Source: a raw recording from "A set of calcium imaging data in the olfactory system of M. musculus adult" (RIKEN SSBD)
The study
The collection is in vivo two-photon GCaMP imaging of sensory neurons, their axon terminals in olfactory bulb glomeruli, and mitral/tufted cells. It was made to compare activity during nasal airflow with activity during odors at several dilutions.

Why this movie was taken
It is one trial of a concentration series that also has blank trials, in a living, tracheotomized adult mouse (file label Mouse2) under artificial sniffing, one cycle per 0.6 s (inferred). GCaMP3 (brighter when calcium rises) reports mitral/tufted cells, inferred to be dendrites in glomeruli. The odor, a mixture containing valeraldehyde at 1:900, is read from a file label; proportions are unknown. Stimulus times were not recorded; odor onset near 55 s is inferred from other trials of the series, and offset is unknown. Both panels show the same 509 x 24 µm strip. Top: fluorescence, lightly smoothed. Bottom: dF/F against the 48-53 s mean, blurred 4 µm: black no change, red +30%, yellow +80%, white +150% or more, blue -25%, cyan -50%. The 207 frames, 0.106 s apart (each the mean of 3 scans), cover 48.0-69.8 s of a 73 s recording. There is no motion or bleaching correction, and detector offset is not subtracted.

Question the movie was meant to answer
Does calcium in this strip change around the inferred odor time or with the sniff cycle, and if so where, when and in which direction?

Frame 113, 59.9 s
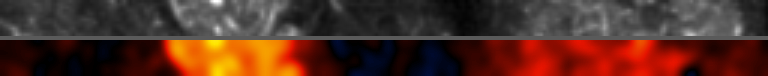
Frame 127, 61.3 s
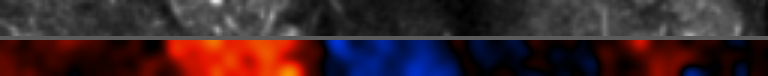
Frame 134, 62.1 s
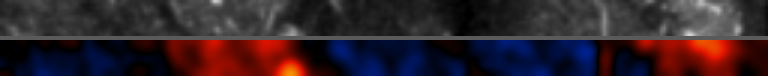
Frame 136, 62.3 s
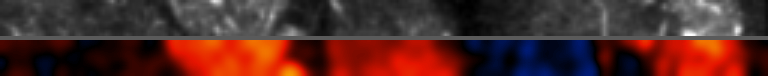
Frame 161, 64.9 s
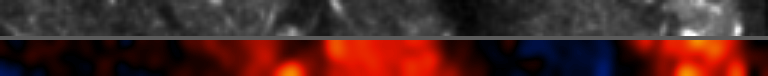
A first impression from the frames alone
One glomerular region is excited, then suppressed, then excited for seconds after odor probably ends. Frames: the rise at 55.1 s is gone by about 57.1 s, the region lies below its mean around 59-62 s with its deepest low near 61.3 s, and it switches to strong excitation between 62.1 and 62.3 s that grows over several sniffs to 64.7 s. Notes: the rebound also occurs at 1:2700, not in the blank, and at 1:100 suppression persists. Inference: post-inhibitory release, presynaptic inhibition lifting, or falling concentration passing back through an excitatory range as odor washes out. The last option predicts a concentration-dependent delay and fits the persistent suppression at 1:100.

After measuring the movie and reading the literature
A suppressed smell-map unit fires after odor ends
In one trial, a region of a mouse's olfactory bulb lit up when an odor began, fell below its resting level while the odor probably continued, and lit up again for at least seven seconds after it probably stopped; the late rise was clear in 2 of 4 odor trials and missing at the strongest dose and with no odor.

What could not be tested comes first: there is no odor trace, no repeat at 1:900, no receptor-axon imaging and no block of inhibition. The cause is therefore inferred.

The sequence itself is real in this movie. In the central glomerulus-like region calcium rises by 108% when odor arrives, is near baseline by 57-58.5 s, sits 16% below at 59-62 s, and from 62.2 s shows sniff-locked excitation peaking at +83% (sniff average) at 64.5 s and still present at the end, 69.8 s. With a threshold set on 48-51.4 s, 73 of 74 late frames exceed 4 SD, against 0 of 32 held-out pre-odor frames. Six tiles agree, neighbours move differently, and shifts are below 1 um, so motion, frame averaging and display are unlikely sources.

The full three-phase sequence occurs in 1 of 4 odor trials. The late rise is clear in 2 of 4 (1:900; 1:2700, 68/74 frames), doubtful in the 1:8100 benzaldehyde trial (8/74, close to its false rate), and absent at 1:100 and in the blank (0/74 each). The blank is not flat, which the first reader did not report: the region rises by 48% and falls below baseline after about 61.7 s. This places the likely valve window at about 55-61.5 s and reveals a flow or contamination response, but not a rebound.

Simple post-inhibitory rebound is weakened: 1:2700 rises from +16%, the blank's level, apart from a brief dip shared with the blank, and the deepest suppression (1:100) gives no rise. Release from imaged neighbours fits 1:900 and 1:100 but not 1:2700 or 1:8100. I favour falling residual odor passing through an excitatory range (about 50%). For it: the non-monotonic post-odor level (-49, +75, +41% from strong to weak valeraldehyde mix) and, at 1:900, a sniff-locked excess that begins odor-like and fades over about 6 s. Against it: onset is not later at 1:900 than at 1:2700, the excess phase after odor differs from that during odor, and 1:100 shows no delayed rise before the movie ends.

A temporary gain of the airflow rhythm is possible, better at 1:2700 than 1:900, but a fading odor component explains it as well.

Excitation after odor in glomeruli suppressed during it is in print (PMC13066794), as are non-monotonic dose responses (PMC11908152). The first says mixtures and concentration remain to be tested, so this is a small new case of a known kind, from one mouse and single trials. The probable source paper could not be opened. Trial order, inferred from file numbers, allows odor carry-over after 1:100.

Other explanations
1. Classical post-inhibitory rebound in the same cells, about 15%. For: onset near offset. Against: 1:2700 rises though it was +16% at 59-62 s, equal to the blank, apart from a brief dip near 61.9 s also seen in the blank; the deepest suppression (1:100) gives no rise. Not tested by blocking inhibition.
2. Release of lateral or presynaptic inhibition from imaged neighbours, about 15%. For: at 1:900 G2 is anticorrelated with G1 (-0.70) and G3 (-0.72) over 59-69.4 s, and with G1 at 1:100 (-0.78). Against: not at 1:2700 (G1 -0.19, G3 +0.41) or Bz 1:8100 (G1 +0.78). Unimaged neighbours remain possible.
3. Receptor-neuron inhibition, antagonism or depolarization block lifting, about 10% as a separate cause; needs axon imaging. Loss of the sniff rhythm at 1:100 fits but does not prove it.
4. Odor carried over in the line, or trial order, about 6%: 1:100 is file 40 and 1:2700 is 43; the main file's number is unknown. Not excluded.
5. Pure valve or flow artefact, about 3%: the blank has a flow response but goes negative afterwards, 0/74 frames.
6. Motion, focus or display, <1%.

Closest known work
Nearest, opened by passages: PMC13066794, post-odor dynamics in mice and locusts, iScience 2026. Same = glomeruli suppressed during odor are excited after offset, for seconds, with a PID-verified offset. Differs = monomolecular odors at fixed concentration; it says mixtures and concentration dependence remain to be tested. Left as new here: a non-monotonic post-odor level over three valeraldehyde-mix doses, and a late rise without prior sustained suppression at 1:2700, each from single trials. It cites Patterson et al. 2013 PNAS (not opened).
PMC11908152 (opened by passages): same = increasing-then-decreasing dose responses of M/T glomeruli, explained by intra- and interglomerular inhibition; differs = no offset analysis in passages read.
PMC8059884 (opened by passages): M/T suppression nearly always has matching glutamate suppression; no dose-dependent offset rise in passages read.
PMC4219419 (opened by passages): occasional mitral off-responses, none in almost 1000 external tufted cell-odor pairs.
PMC3578271 (opened by passages): juxtaglomerular OFF responses, shown locked to offset by varying duration.
PMC6397952 (opened by passages): M/T cells responding to concentration decrements.
PMC7335155 (opened by passages): mixture antagonism in receptor neurons.
PMC5719977 (opened by passages): history-dependent mitral responses; no match in passages read.

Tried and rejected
Drift, focus, saturation, duplicated frames: no support. Mixed ROI: six tiles agree. Sustained suppression as a necessary trigger: against, by 1:2700. Dose-delayed onset: not seen between 1:900 and 1:2700. A clear rise at Bz 1:8100: not upheld, 8/74 frames with a 2/32 false rate. Imaged neighbours as a general cause: the sign of the correlation is not consistent across trials. Blank inactive: wrong for the on-period, right for the late rise. Afterimage and depolarization-block searches gave no closer match.

